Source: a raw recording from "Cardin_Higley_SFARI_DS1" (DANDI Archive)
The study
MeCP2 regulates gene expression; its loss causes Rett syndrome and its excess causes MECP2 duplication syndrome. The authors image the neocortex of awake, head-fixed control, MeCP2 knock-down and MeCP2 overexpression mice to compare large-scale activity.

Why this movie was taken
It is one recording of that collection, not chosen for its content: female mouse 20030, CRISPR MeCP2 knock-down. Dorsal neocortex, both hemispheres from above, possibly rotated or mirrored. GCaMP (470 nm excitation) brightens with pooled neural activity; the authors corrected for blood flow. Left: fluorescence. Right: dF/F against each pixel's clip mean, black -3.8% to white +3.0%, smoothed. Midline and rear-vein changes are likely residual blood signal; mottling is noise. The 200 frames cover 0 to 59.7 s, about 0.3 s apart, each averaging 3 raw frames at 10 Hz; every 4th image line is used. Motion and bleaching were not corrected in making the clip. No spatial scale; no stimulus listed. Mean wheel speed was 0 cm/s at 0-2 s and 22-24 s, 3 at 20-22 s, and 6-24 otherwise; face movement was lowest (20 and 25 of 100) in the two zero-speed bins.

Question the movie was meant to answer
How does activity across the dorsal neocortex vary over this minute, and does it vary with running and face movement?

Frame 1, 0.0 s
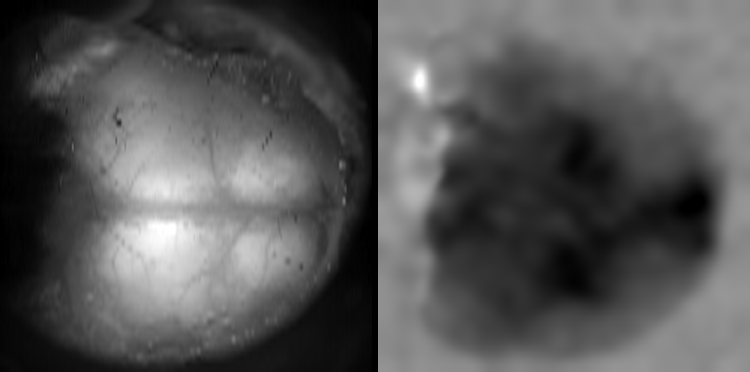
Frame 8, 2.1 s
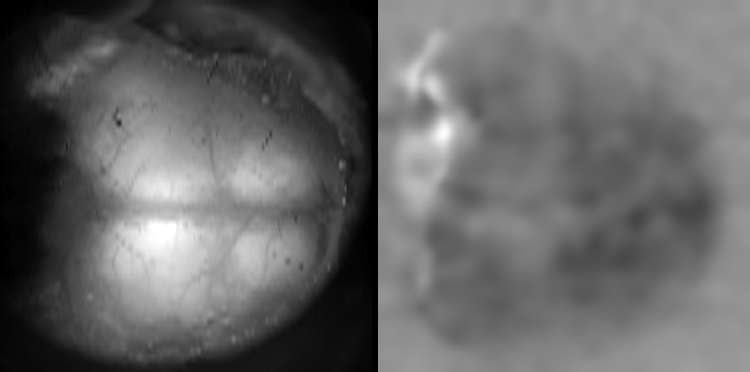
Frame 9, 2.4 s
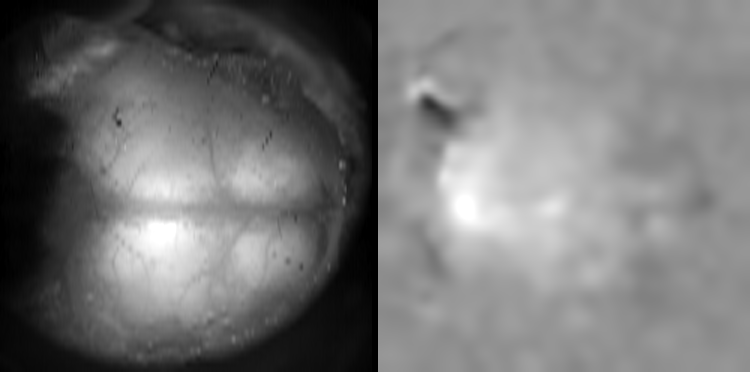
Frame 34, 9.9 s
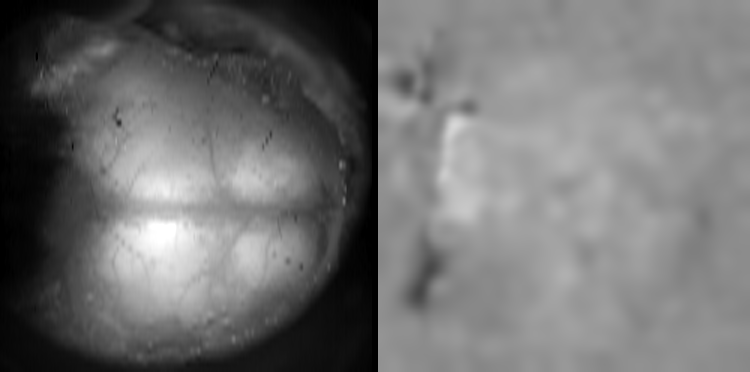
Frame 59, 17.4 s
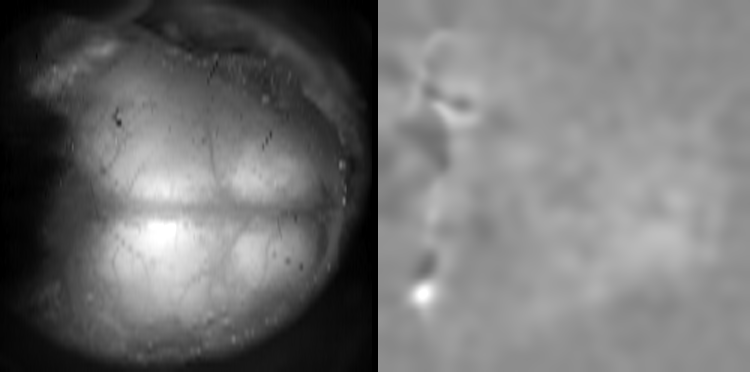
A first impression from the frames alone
Each broad low is followed by an overshoot whose size seems to follow the depth of the low, not running speed. Seen: values in the notes pair a low of about 2% with a later peak of 1.3% (3.6 s), 2.5% with 1.6% (26.1 s), 1.3% with 0.9% (53.7 s), and 0.7% with only a modest rise (35.7 s). The overshoots end within about 1-2 s although running continues, and two of the four have no recorded stop. Inference: the burst may be a rebound from a quiet state (recovered synaptic resources, released inhibition, or a resynchronising thalamic or arousal volley) rather than a locomotion signal. The pattern would explain why activity does not grade with speed. Alternatives: a larger arousal change produces both a deeper low and a bigger burst, or filtering or regression for blood flow creates overshoots in proportion to steps. Four events, one truncated at the clip start, cannot separate these.

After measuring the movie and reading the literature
Burst after a cortical lull is movement-linked
In this mouse, four lulls in cortical activity are each followed by a brief burst, and deeper lulls precede bigger bursts, but bursts as large occur with no lull, and across 40 upswings in six clips burst size goes with how much movement increases rather than with the depth of the lull, so an ordinary movement-onset response is more likely than a rebound.

First, the limits: the movies lack a reference channel and fine behavioural traces, so cause is untested, and the main clip has four events.

When this mouse's cortex leaves a quiet spell, activity briefly passes its running level. That is real in 4 of 4 lows: -2.46, -2.95, -0.82 and -1.51% are followed by +1.45, +1.93, +0.73 and +0.92%, against 0.07% background noise. Motion is sub-pixel.

The claim that burst size follows depth is weaker. The order is perfect, and matched surrogates give p of 0.024-0.034 for the deepest four to six lows, but low duration orders them equally well and the relation fades to rho 0.14 with 14 lows. Against the plateau after each burst, a 0.85% low precedes a 1.58% burst and a 2.98% low precedes 0.94%. Four of seven peaks above 0.9% had no broad low before them. Depth is measured against the mean of a mostly running minute, which the excerpt itself imposes; clipping understates the 24 s low.

Across 40 upswings in six clips, burst size goes with the rise in face movement (rho 0.49-0.67 by definition, never matched in 1000 time shifts) and, in 37 with wheel data, with the rise in wheel speed (0.35-0.77). It does not go with depth (-0.18). In mice 107 and 112, 5-7% bursts come near movement onset without an unusual dip.

Several results go against this reading. In the main clip depth and face increment are inseparable. In mouse 102 face increments barely vary while bursts range from 0.66 to 1.80%, and its four deepest lows are ordered by depth, though not its deepest eight. In mouse 112 similar face increments precede very different peaks. The bursts at 35.7 and 53.7 s have no visible onset in 2-s bins.

I infer a movement or arousal onset transient, at about 0.65. The nearest paper I opened, PMC10120783, reports the same shape in walking mice: widespread activation at start that diminishes in steady walk, with fluorescence falling as speed rises. What remains new is only the possible depth scaling, which these clips do not establish. Simple high-pass filtering is unlikely because the lows persist. Residual blood signal is not excluded: the vein region covaries at zero lag, and GFP alone can show an onset transient. The record reports no overshoot analysis, and no source paper was found.

A decisive test needs full sessions with 10-Hz wheel, face and reference-channel traces.

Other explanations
1. Residual blood-volume signal (about 0.35 that it contributes appreciably; 0.1 whole cause). For: vein ROI covaries at zero lag, r 0.42, with peaks near 3.6, 26 and 53.7 s; bursts at 3.6 and 53.7 s strongest near the rear vein; GFP alone shows an onset transient and a later fall. Against: large vein peaks at 28.2, 33.6, 38.4 s have small cortical peaks; the 43.8 s burst has little vein signal. Not excluded.
2. Linear high-pass filtering (about 0.05). Simulated time constants fast enough to end bursts in 1 s collapse a 2.4-s low from -2.33 to -0.14%; the observed first low stays between -2.46 and -2.0% for 1.5 s and about -0.7% persists from 54.6 s. Nonlinear or regression overshoot untested.
3. Depth-dependent rebound (about 0.1). For: ordering of the deepest few lows in 2 of 6 clips. Against: 4 of 7 main-clip peaks lack a broad low; small peaks after deep rest in mice 12 (0.02%) and 112 (-0.98%); no positive pooled relation.
4. Chance plus slow baseline drift producing the scaling itself (about 0.3; not exclusive of the onset account): n=4 and loosens with a local baseline.
5. Brain motion (about 0.05): sub-pixel, weakly correlated, though front-edge correlation reaches 0.50.

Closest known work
Nearest: PMC10120783 (opened at passages): widefield GCaMP6f in head-fixed walking mice; widespread activation at locomotion start that diminishes at steady walk, and fluorescence falls with speed during steady walk. Same: global onset rise, decay despite continued walking, no positive speed grading. Left as new: only the untested scaling with prior depth; no MeCP2 there.
PMC10997332 (opened at passages): widefield locomotion-onset responses, and an eGFP control with a fast onset transient in clear-skull mice and a slow decrease in both preparations. Supports the blood rival; no depth test in the passages read.
PMC12119086 (opened at passages): about 1% transient GFP increase at locomotion onset in V1, two-photon.
PMC10238096 (opened at passages): noradrenergic axons transient, cholinergic sustained in movement bouts; a possible drive.
PMC7213975 (opened at passages): MeCP2 loss from interneurons alters firing modulation at locomotion onset; electrophysiology.
PMC12369306 (abstract only): rebound after optogenetic activation of interneurons, anaesthetised V1; not spontaneous.

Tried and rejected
Phase-correlation motion estimate: near-zero shifts, no positive control; replaced by a gradient method with imposed shifts. First surrogate test: number of lows not matched, p=0 discarded; replaced by a check. Trough-only correlations are biased negative by slow trends. Generous maximum-bin face increment (rho 0.77 for 37 rises) replaced by three definitions and a shift null. Pixelwise depth-overshoot correlation (rho 0.71, 0.73, 0.25, 0.41) favours a shared map at first sight but is not used: display damping makes any global signal give it. Group comparison not attempted: one control clip, no overexpression clip.
Excerpting and projection: depth is relative to a clip mean dominated by running, and the 60-s cut truncates the first low; this can create or alter the apparent scaling. Clipping at -3.8% affects 16% of ROI pixels at 24.0 s and 4% at the top at 26.1 s, so the deepest low is understated; other event frames are unclipped. Averaging to 0.3 s and 5-px smoothing can blunt bursts but would not create an overshoot (inference).

